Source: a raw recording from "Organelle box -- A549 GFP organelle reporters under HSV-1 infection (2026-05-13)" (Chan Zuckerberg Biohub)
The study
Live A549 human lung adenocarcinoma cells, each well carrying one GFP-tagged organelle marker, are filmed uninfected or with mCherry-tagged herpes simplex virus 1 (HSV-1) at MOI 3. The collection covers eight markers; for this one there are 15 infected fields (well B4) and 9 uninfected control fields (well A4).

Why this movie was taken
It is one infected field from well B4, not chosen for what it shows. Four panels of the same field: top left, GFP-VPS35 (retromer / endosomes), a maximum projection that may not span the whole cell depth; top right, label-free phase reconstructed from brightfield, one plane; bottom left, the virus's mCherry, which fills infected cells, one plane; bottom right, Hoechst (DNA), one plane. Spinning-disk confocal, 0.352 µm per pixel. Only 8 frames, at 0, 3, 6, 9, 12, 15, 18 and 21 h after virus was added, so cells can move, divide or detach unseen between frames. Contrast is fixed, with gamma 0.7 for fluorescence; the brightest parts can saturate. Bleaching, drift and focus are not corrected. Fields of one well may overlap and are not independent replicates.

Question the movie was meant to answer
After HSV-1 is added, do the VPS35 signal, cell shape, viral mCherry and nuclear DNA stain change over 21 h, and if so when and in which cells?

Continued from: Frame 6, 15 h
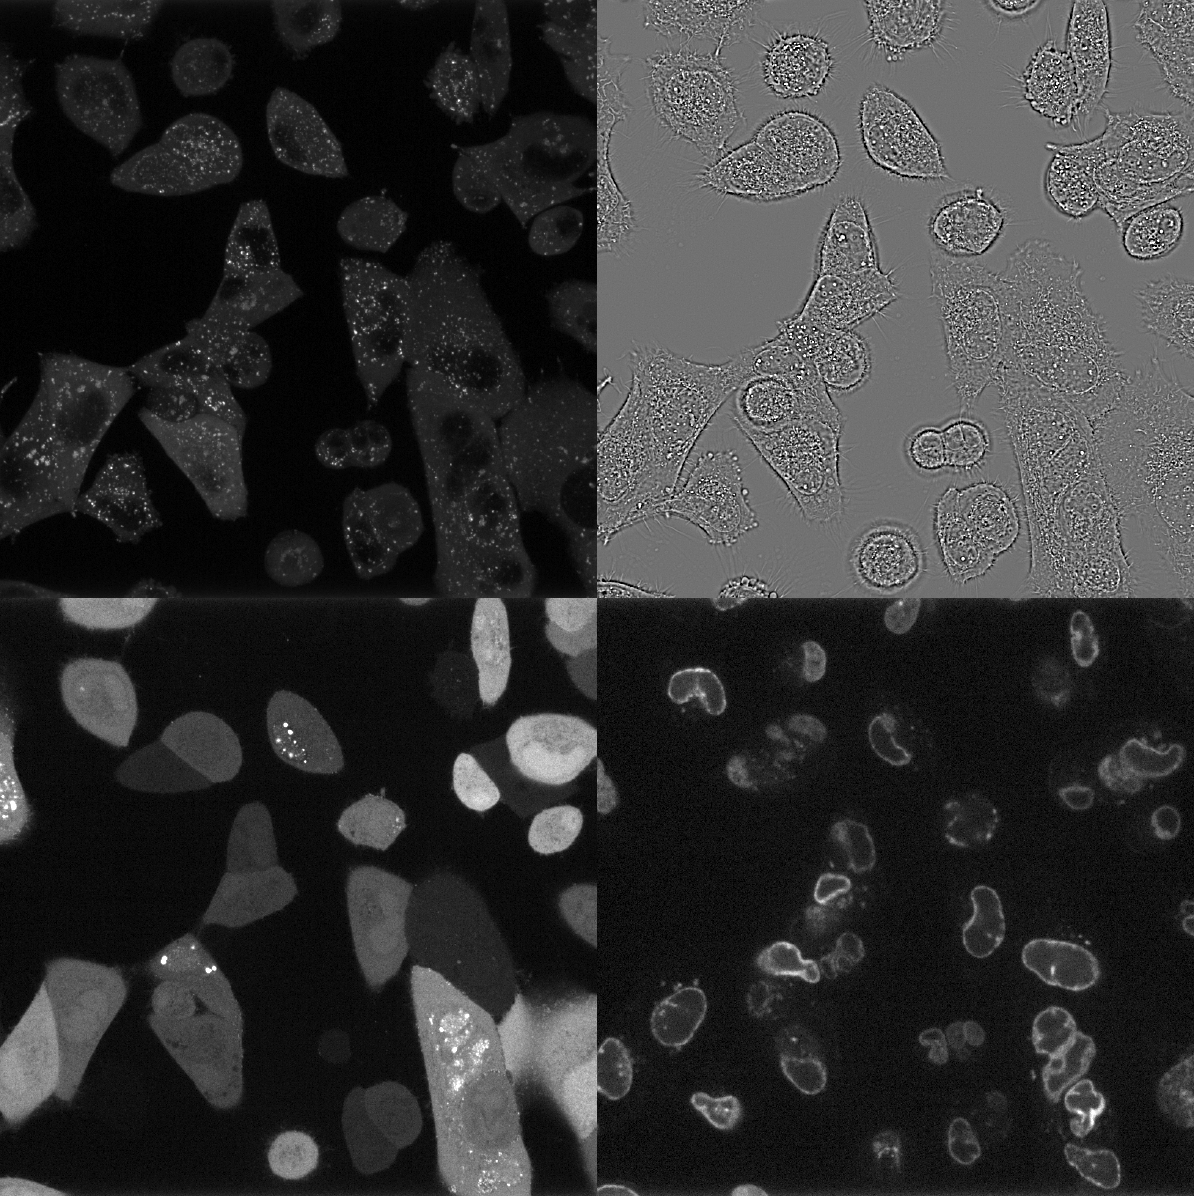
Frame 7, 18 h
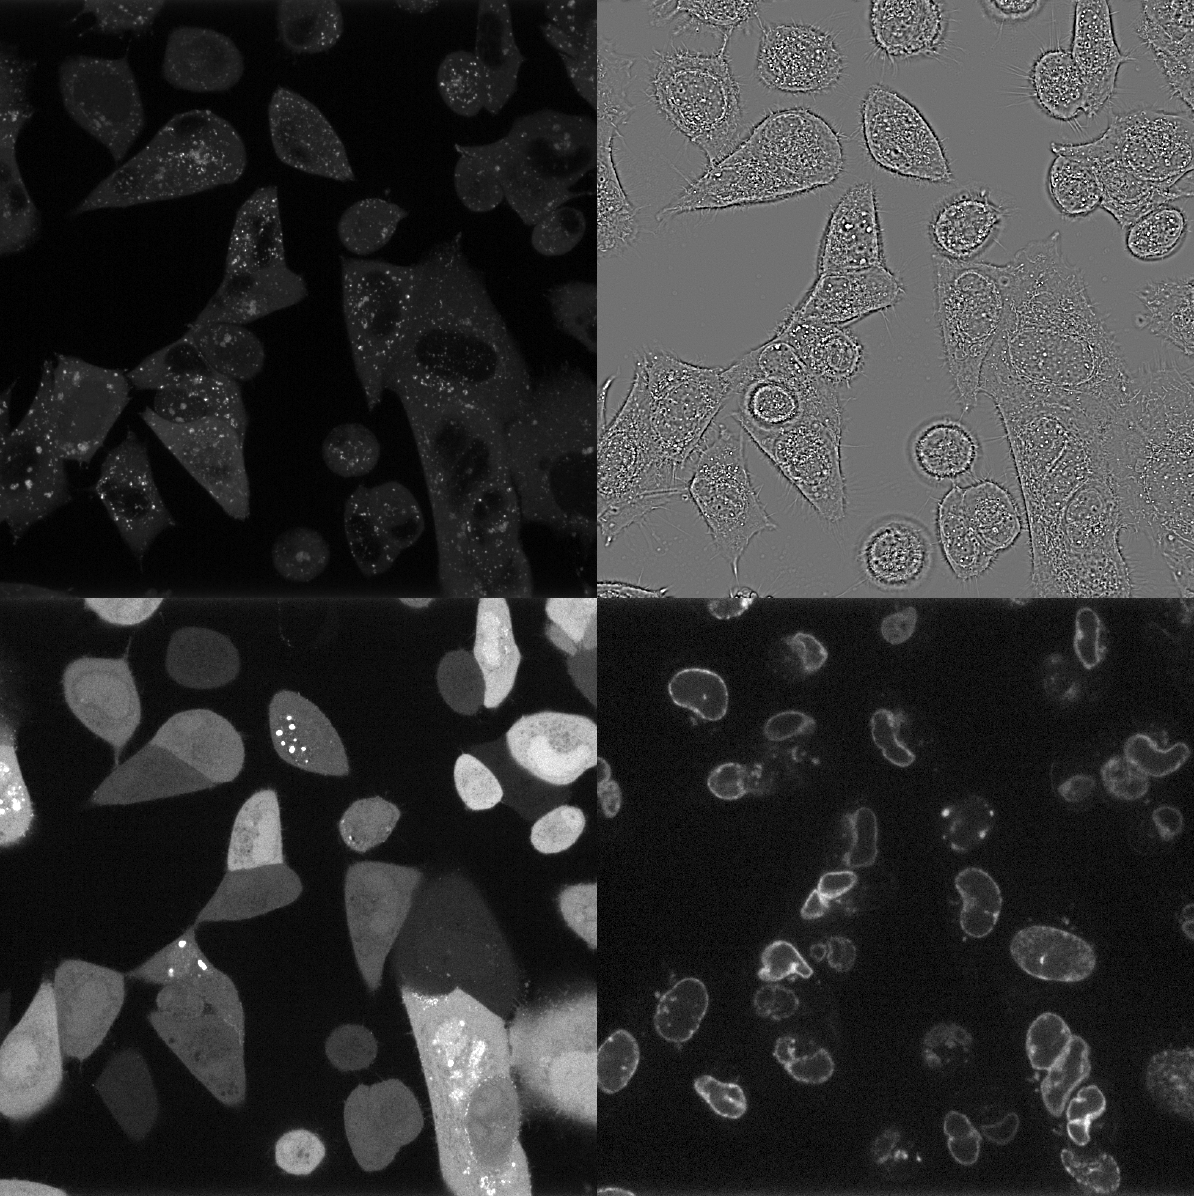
Infection now catches up with the late cells. The fully rounded upper cell has begun to spread again, from about 390 to 550 µm², and turned mCherry-positive, so its rounding is at least partly reversible; its chromatin has become rimmed and irregular. The contracted lower-left cell, which already had a Hoechst rim without mCherry, now expresses it, supporting chromatin change before detectable reporter. The upper cell of the central pair rises most steeply, alongside large vesicle-like bodies, yet keeps VPS35 puncta.

In a rim-nucleus cell of the lower-left group, diffuse GFP-VPS35 now fills the nucleus that excluded it at 15 h: the nuclear signal goes from under half to nearly nine-tenths of the surrounding cytoplasm while mCherry hardly changes. The upper-left cell's nucleus looks similarly filled. The nuclear envelope may be losing its barrier, as pore dilation does in other HSV-1 infections (PMC6584977); cytoplasm overlying the nucleus could mimic it.

In the low pair, the sharp difference in mCherry between neighbours has gone. The dumbbell body with small nuclei is now one round, evenly positive cell. HSV-1 glycoproteins can fuse cells, but expression could simply have evened out in the pair, and the dumbbell may be failed division.

The teardrop's foci have enlarged and the long cell's clumps are coarser. The early rounded cell's chromatin is condensing into fewer, brighter clumps.

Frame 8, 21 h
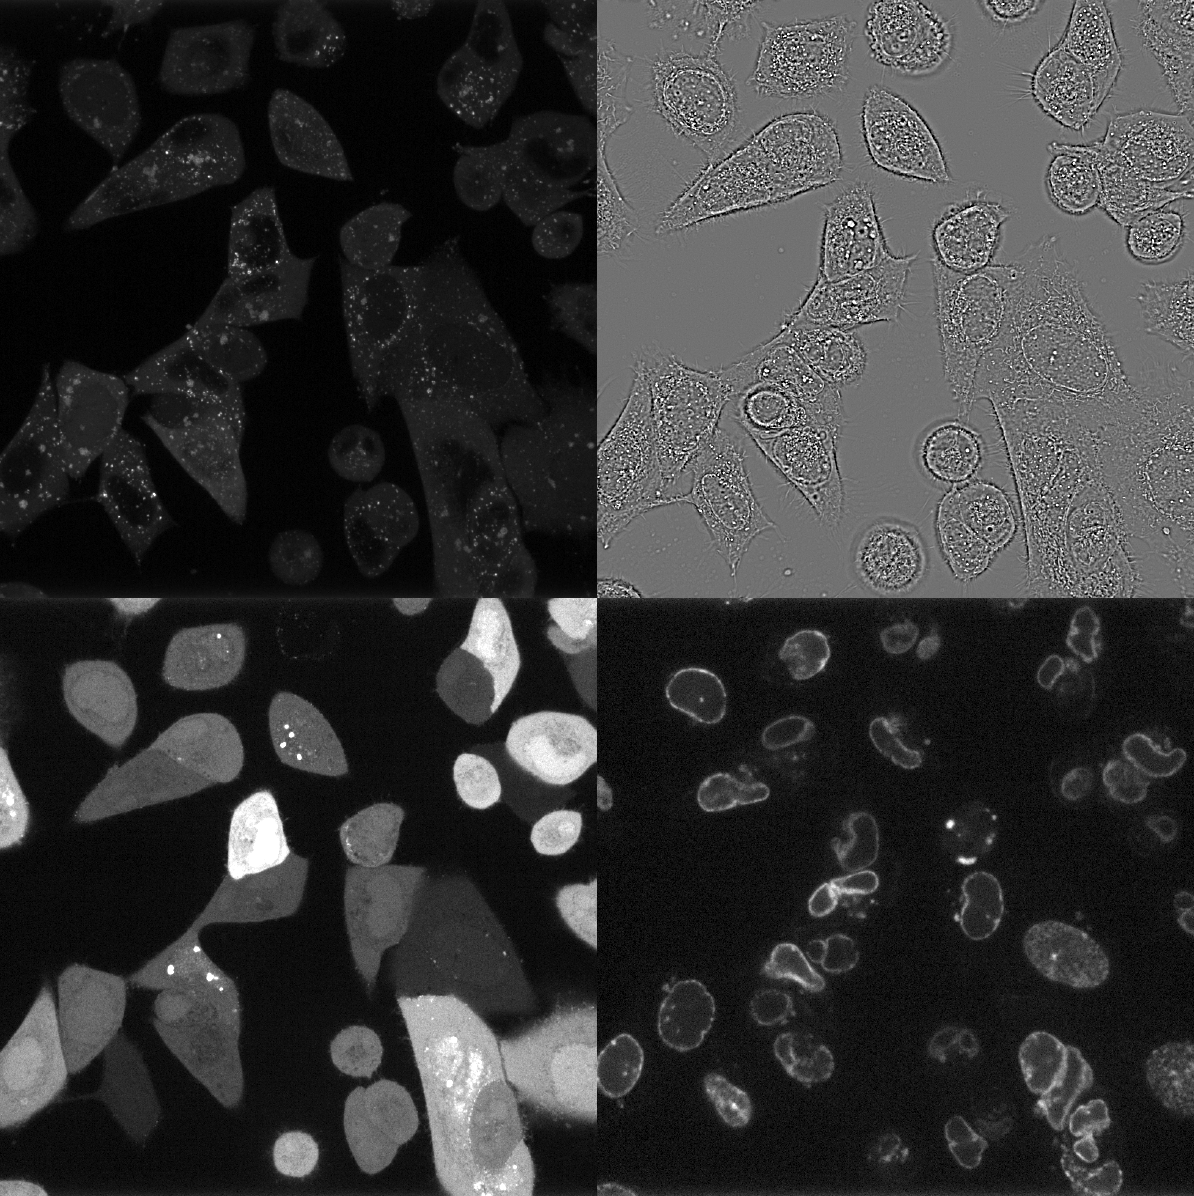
Over these last 3 h infection intensifies in single cells rather than spreading evenly. In the upper cell of the central pair mCherry reaches saturation, most strongly over the nucleus, while its neighbour stays much dimmer across a sharp boundary. The respread upper cell brightens and gains mCherry foci as its chromatin settles into a smoother rim. The low pair again shows distinct lobes, which weakens the idea that it fused.

The big weakly positive cell now loses nuclear exclusion of VPS35: diffuse signal over its nucleus rises from about 0.4 to 0.8 of the cytoplasmic level. In the same interval its already fading Hoechst rim gives way to a textured, larger nucleus, and its VPS35 puncta thin out. A weakened nuclear envelope could link these changes, though cell flattening and focus could contribute. The strongly positive cell at its flank keeps a textured nucleus, so high mCherry need not mean displaced chromatin in this plane. The early rounded cell's chromatin has condensed into two main clumps, probably late damage, yet the cell remains intact.

VPS35 puncta persist even in the brightest central cell, whose nucleus still excludes VPS35. In the small round cell above the low pair, mCherry rises and VPS35 gathers between two dark nuclear lobes. Retromer is therefore rearranged differently from cell to cell by 21 h.

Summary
HSV-1 enters, delivers its DNA to the nucleus and turns the cell to virus production; in other work, expanding replication compartments press host chromatin to the nuclear edge (PMC6832731). Here, connected A549 islands (0 h) pulled apart from 3 to 6 h, leaving retraction fibres. Four cells rounded by 3 h and by 6 h all carried mCherry, two distinctly and two faintly. Expression spread through attached cells at 9-12 h and late starters joined by 15-21 h, so nearly all visible cells were positive at the end. Such staggering fits differences in viral dose or in the pace of infection; other HSV-1 work also finds onsets more than 3 h apart (PMC5671993). Some late cells could reflect secondary spread. Hoechst rims around dark interiors appeared by 6 h and became common by 12-15 h. VPS35, which marks retromer endosomes and a cytosolic pool, lost about half its puncta per cell area, unevenly between cells, and by 18-21 h diffuse signal covered some nuclei that had excluded it. Most cells remained attached, and clear death was rare.

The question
The movie and its controls answer most of it. Viral mCherry rises first in the rounded cells (3-6 h), then in most attached cells: about 2% of the field is positive at 6 h, 38% at 12 h and 57% at 21 h. Chromatin rims appear in early cells at 6 h and are widespread at 12-15 h, usually with mCherry but sometimes before it. Cell-covered area falls from 83% to 53%, whereas two uninfected fields keep spreading and stay joined; contraction therefore goes with infection, even in cells still mCherry-negative at 6 h. VPS35 puncta per cell area fall by nearly half here and in a second infected field, but by under 5% in the two uninfected fields, so bleaching alone does not explain the loss, although rounding may contribute. Diffuse signal also dims in the controls, but by about half as much. Puncta loss does not track mCherry: the brightest central cell keeps its puncta while the big weakly positive cell loses half. All controls come from one other well.

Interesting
1. VPS35 lost its nuclear exclusion in infected cells. The nuclear-to-cytoplasmic signal rose from about 0.4 to 0.75 across the field and likewise in a second infected field, but stayed near 0.35 in two uninfected fields. Single nuclei changed within 3 h: one lower-left cell between 15 and 18 h, the big weakly positive cell between 18 and 21 h, the latter as its Hoechst rim faded. Brighter mCherry cells kept dark nuclei, so leakage of the mCherry signal is not the cause. A failing nuclear envelope is possible, as pores dilate in other HSV-1 infections (PMC6584977). Confidence is moderate, because rounding puts cytoplasm over nuclei in the projection and GFP could be cleaved from VPS35. Z-stacks with an inert nuclear-import reporter and a lamin marker would test it.

2. mCherry foci grew over the nuclei of the long and teardrop cells (12-21 h), while equally positive cells lacked them. They could be assembly sites, replication compartments or protein aggregates; tagged capsid protein can aggregate in nuclei (PMC3432071), but this reporter's fusion is not stated. The foci are clear, but their identity is not. Staining for capsid protein and ICP8, or electron microscopy, would tell.

3. Rounding partly reversed in some cells: one early rounded cell flattened by 9 h, and the upper cell, about 390 µm² when rounded at 15 h, reached about 700 µm² by 21 h while turning positive, still under half its 6 h footprint. Adhesion may be lost transiently rather than at a terminal stage. Confidence is moderate, given 3 h gaps. Imaging every few minutes with actin and focal-adhesion markers would test this.

